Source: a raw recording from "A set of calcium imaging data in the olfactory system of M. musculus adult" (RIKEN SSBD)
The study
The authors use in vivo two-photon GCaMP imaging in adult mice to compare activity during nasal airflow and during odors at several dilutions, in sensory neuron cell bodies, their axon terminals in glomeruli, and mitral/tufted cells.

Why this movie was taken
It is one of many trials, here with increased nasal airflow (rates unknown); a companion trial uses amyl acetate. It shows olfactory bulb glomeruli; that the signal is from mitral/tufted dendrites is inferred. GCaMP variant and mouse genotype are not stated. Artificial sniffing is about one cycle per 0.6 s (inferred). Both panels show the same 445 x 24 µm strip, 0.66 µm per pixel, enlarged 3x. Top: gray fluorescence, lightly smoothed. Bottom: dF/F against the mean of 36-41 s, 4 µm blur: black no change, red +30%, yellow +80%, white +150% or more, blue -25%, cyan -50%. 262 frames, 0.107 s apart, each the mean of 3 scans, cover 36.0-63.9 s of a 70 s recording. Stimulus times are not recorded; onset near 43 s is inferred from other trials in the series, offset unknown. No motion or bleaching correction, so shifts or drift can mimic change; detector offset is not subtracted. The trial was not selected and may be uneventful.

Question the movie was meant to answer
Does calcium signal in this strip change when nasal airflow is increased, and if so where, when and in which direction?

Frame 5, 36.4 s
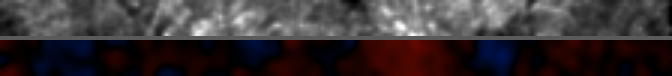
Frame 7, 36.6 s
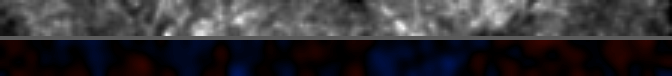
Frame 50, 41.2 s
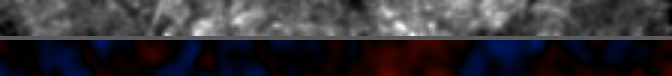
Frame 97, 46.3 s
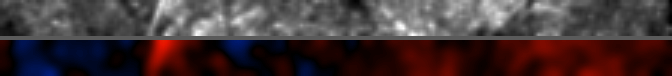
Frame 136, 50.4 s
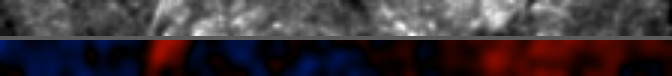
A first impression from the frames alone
One brief burst at onset that does not follow single sniffs and does not recur. Previously quiet neuropil rises to nearly 30% on average at 43.9-44.1 s, when the neighboring stretch is near its mean, and is back at baseline by about 45.2 s, then stays slightly low while the stretch remains driven. The notes say it also occurs, larger, in the amyl acetate trial. It could signal stimulus change (a pressure step, valve transient or trace odor) through fast-adapting receptors or strong feedforward inhibition. The burst is visible in the frames; the cause is inference. The brighter spots within it hint at more than one glomerulus.

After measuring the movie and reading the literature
Smell-map patch lights once at stimulus start
In both recordings opened, one labelled more airflow and one labelled odor, the same patch of a mouse's olfactory bulb lit up once for about one sniff when the stimulus began; what triggers it could not be tested.

Not testable here, and needed for any cause: blank switches, flow ramps, repeats, pressure and vapor records, receptor-terminal imaging. The record has none.

What is seen is a single burst in 2 of 2 movies. In the airflow trial the left 90 µm climbs from 0.02 at 43.5 s to 0.29 at 44.0 s and is near zero by 45.2 s, against a pre-stimulus SD of 0.015. Shifts stay under one display pixel, and larger imposed shifts change the patch by 5% at most. The amyl acetate trial has the same event, nearly twice as large, with a similar map (r = 0.86). Neither movie shows a burst at the apparent offset. Frame averaging and blur soften edges but could not make it.

The comparison limits the meaning. In the odor trial the strongly sniff-locked stretch hardly rises and distal neuropil falls, so the burst does not need the sustained rise seen with airflow. What both trials share is a delivery onset. They could still act on this patch for different reasons.

Two parts of the first description change. The patch is weakly sniff-locked beforehand. And the burst need not ignore sniffs: the patch's own rhythm predicts peaks at 43.99 and 44.17 s, and the bursts peak at 44.02 and 44.12 s. Two of two, but agreement this close has roughly a 2% chance if independent, and a pump-linked trigger would make it dependent. A second-sniff shoulder is a local peak in only half of the patch in one movie.

I also tested whether the patch stops following sniffs afterwards. A first test was biased towards yes. A phase-free version supports it for the whole patch in the airflow trial (p = 0.008 against both before and after), but in the odor trial only against before (0.048; after, 0.143). The outer half holds in both movies; the inner half shows no drop against before in either. In the odor trial other stretches lose sniff-locking too, so that part is not special to the patch. These tests use four or five windows and are uncorrected.

The best account, about even odds, is a shared onset cue followed by adaptation or suppression in one or a few glomeruli (inference). A washed-out trace-odor puff and a pressure step remain live, and adaptation cannot be told from inhibition.

Nearest opened paper: PMC8059884, where mitral/tufted glomeruli adapt or are suppressed over successive odor sniffs. What remains is the same burst in an airflow-labelled and an odor trial, one event each. The likely source, Iwata et al. 2017, could not be opened and may plot these trials. This is a real event of a known kind with an unresolved trigger.

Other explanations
1. Brief trace-odor puff, washed out in 1-2 sniffs (about 25%). For: both trials, onset only, patch-specific, weaker second sniff in part. Against: lower sniff-locking lasting about 9 s in the outer half; but the inner half does not show this, so the evidence is moderate.
2. Flow or pressure step sensed by fast-adapting mechanosensitive receptors (about 20%). For: sniff-locked stretches rise together with it in the airflow trial. Against: burst is larger in the amyl acetate trial, where they hardly rise or fall; 0 of 2 offsets show a burst. A brief onset pressure step in both trials is not excluded.
3. Motion, focus, display or bleaching artefact (<4%). Against: registration and imposed shifts, gray panel, same border in both trials. Axial motion was not measured.
4. Spontaneous event coinciding with onset (about 1%). Against: 2 of 2 movies at onset; largest other event about one sixth as strong.

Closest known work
Nearest: PMC8059884 (opened in passages): glutamate and calcium imaging at mitral/tufted glomerular tufts; successive inhalations give facilitating, adapting and suppressive responses, highly adapting at higher concentration. Same: early response that adapts over sniffs in particular glomeruli. What is left as new: one patch giving the same one-sniff burst at onset of a trial labelled airflow and of an odor trial. That remainder rests on one event per condition.
PMC6597857 (opened in passages): artificial inhalation with GCaMP; some tufted cells excited or suppressed by clean-air inhalation; small transients after odor put down to incomplete clearance. Relevant to the trace-odor rival.
PMC7378796 (opened in passages): odor-free sniff-locking in receptor neurons and bulb projection neurons. Same: sniff-locked baseline. Differs: no onset burst in the passages read.
PMC3578271 (opened in passages): ON, OFF and INHIBITED juxtaglomerular cells; odor stimuli, other cells.
PMC3610170 (opened in passages): sniff-modulated mitral/tufted fluorescence even in clean air.
PMC3027679 (opened in passages): rat nasal flow rate reshapes bulbar odor responses; electrophysiology; no one-sniff burst in the passages read.
PMC8691435 (opened in passages): clean-air glomerular activation in honey bee.
PMC4585128 (opened in passages): habituation after 30 s of odor; much slower.

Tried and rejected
Motion as cause: rejected (the first attempt in a check stopped on a software error and was rerun). Spill from neighbours: the profile drops near 90 µm in both trials. The first permutation test fitted phase on off-stimulus blocks and so favoured suppression; replaced by a check, which weakened the claim from the whole patch in both movies to the outer half. Deconvolution with assumed decay not relied on. Several glomeruli: bright spots exist and the halves differ (FWHM 0.5-0.6 versus 0.7-0.9 s in main; sniff-locking behaves differently), which is compatible with more than one, but maps also follow resting brightness, so undecided. The mean dip after the burst (-0.03 main; -0.02 to 0 amyl acetate) may include drift.
Processing: frames are means of 3 scans (0.107 s), the blur is 4 µm and the detector offset is not subtracted. These smear edges and timing and alter the size of dF/F, but cannot create a 0.6 s, 90 µm burst in the same patch twice. The excerpt covers 36-64 s of 70 s, so 'does not recur' holds only there. The two panels come from the same raw data, so the gray panel checks colour decoding, not the biology.

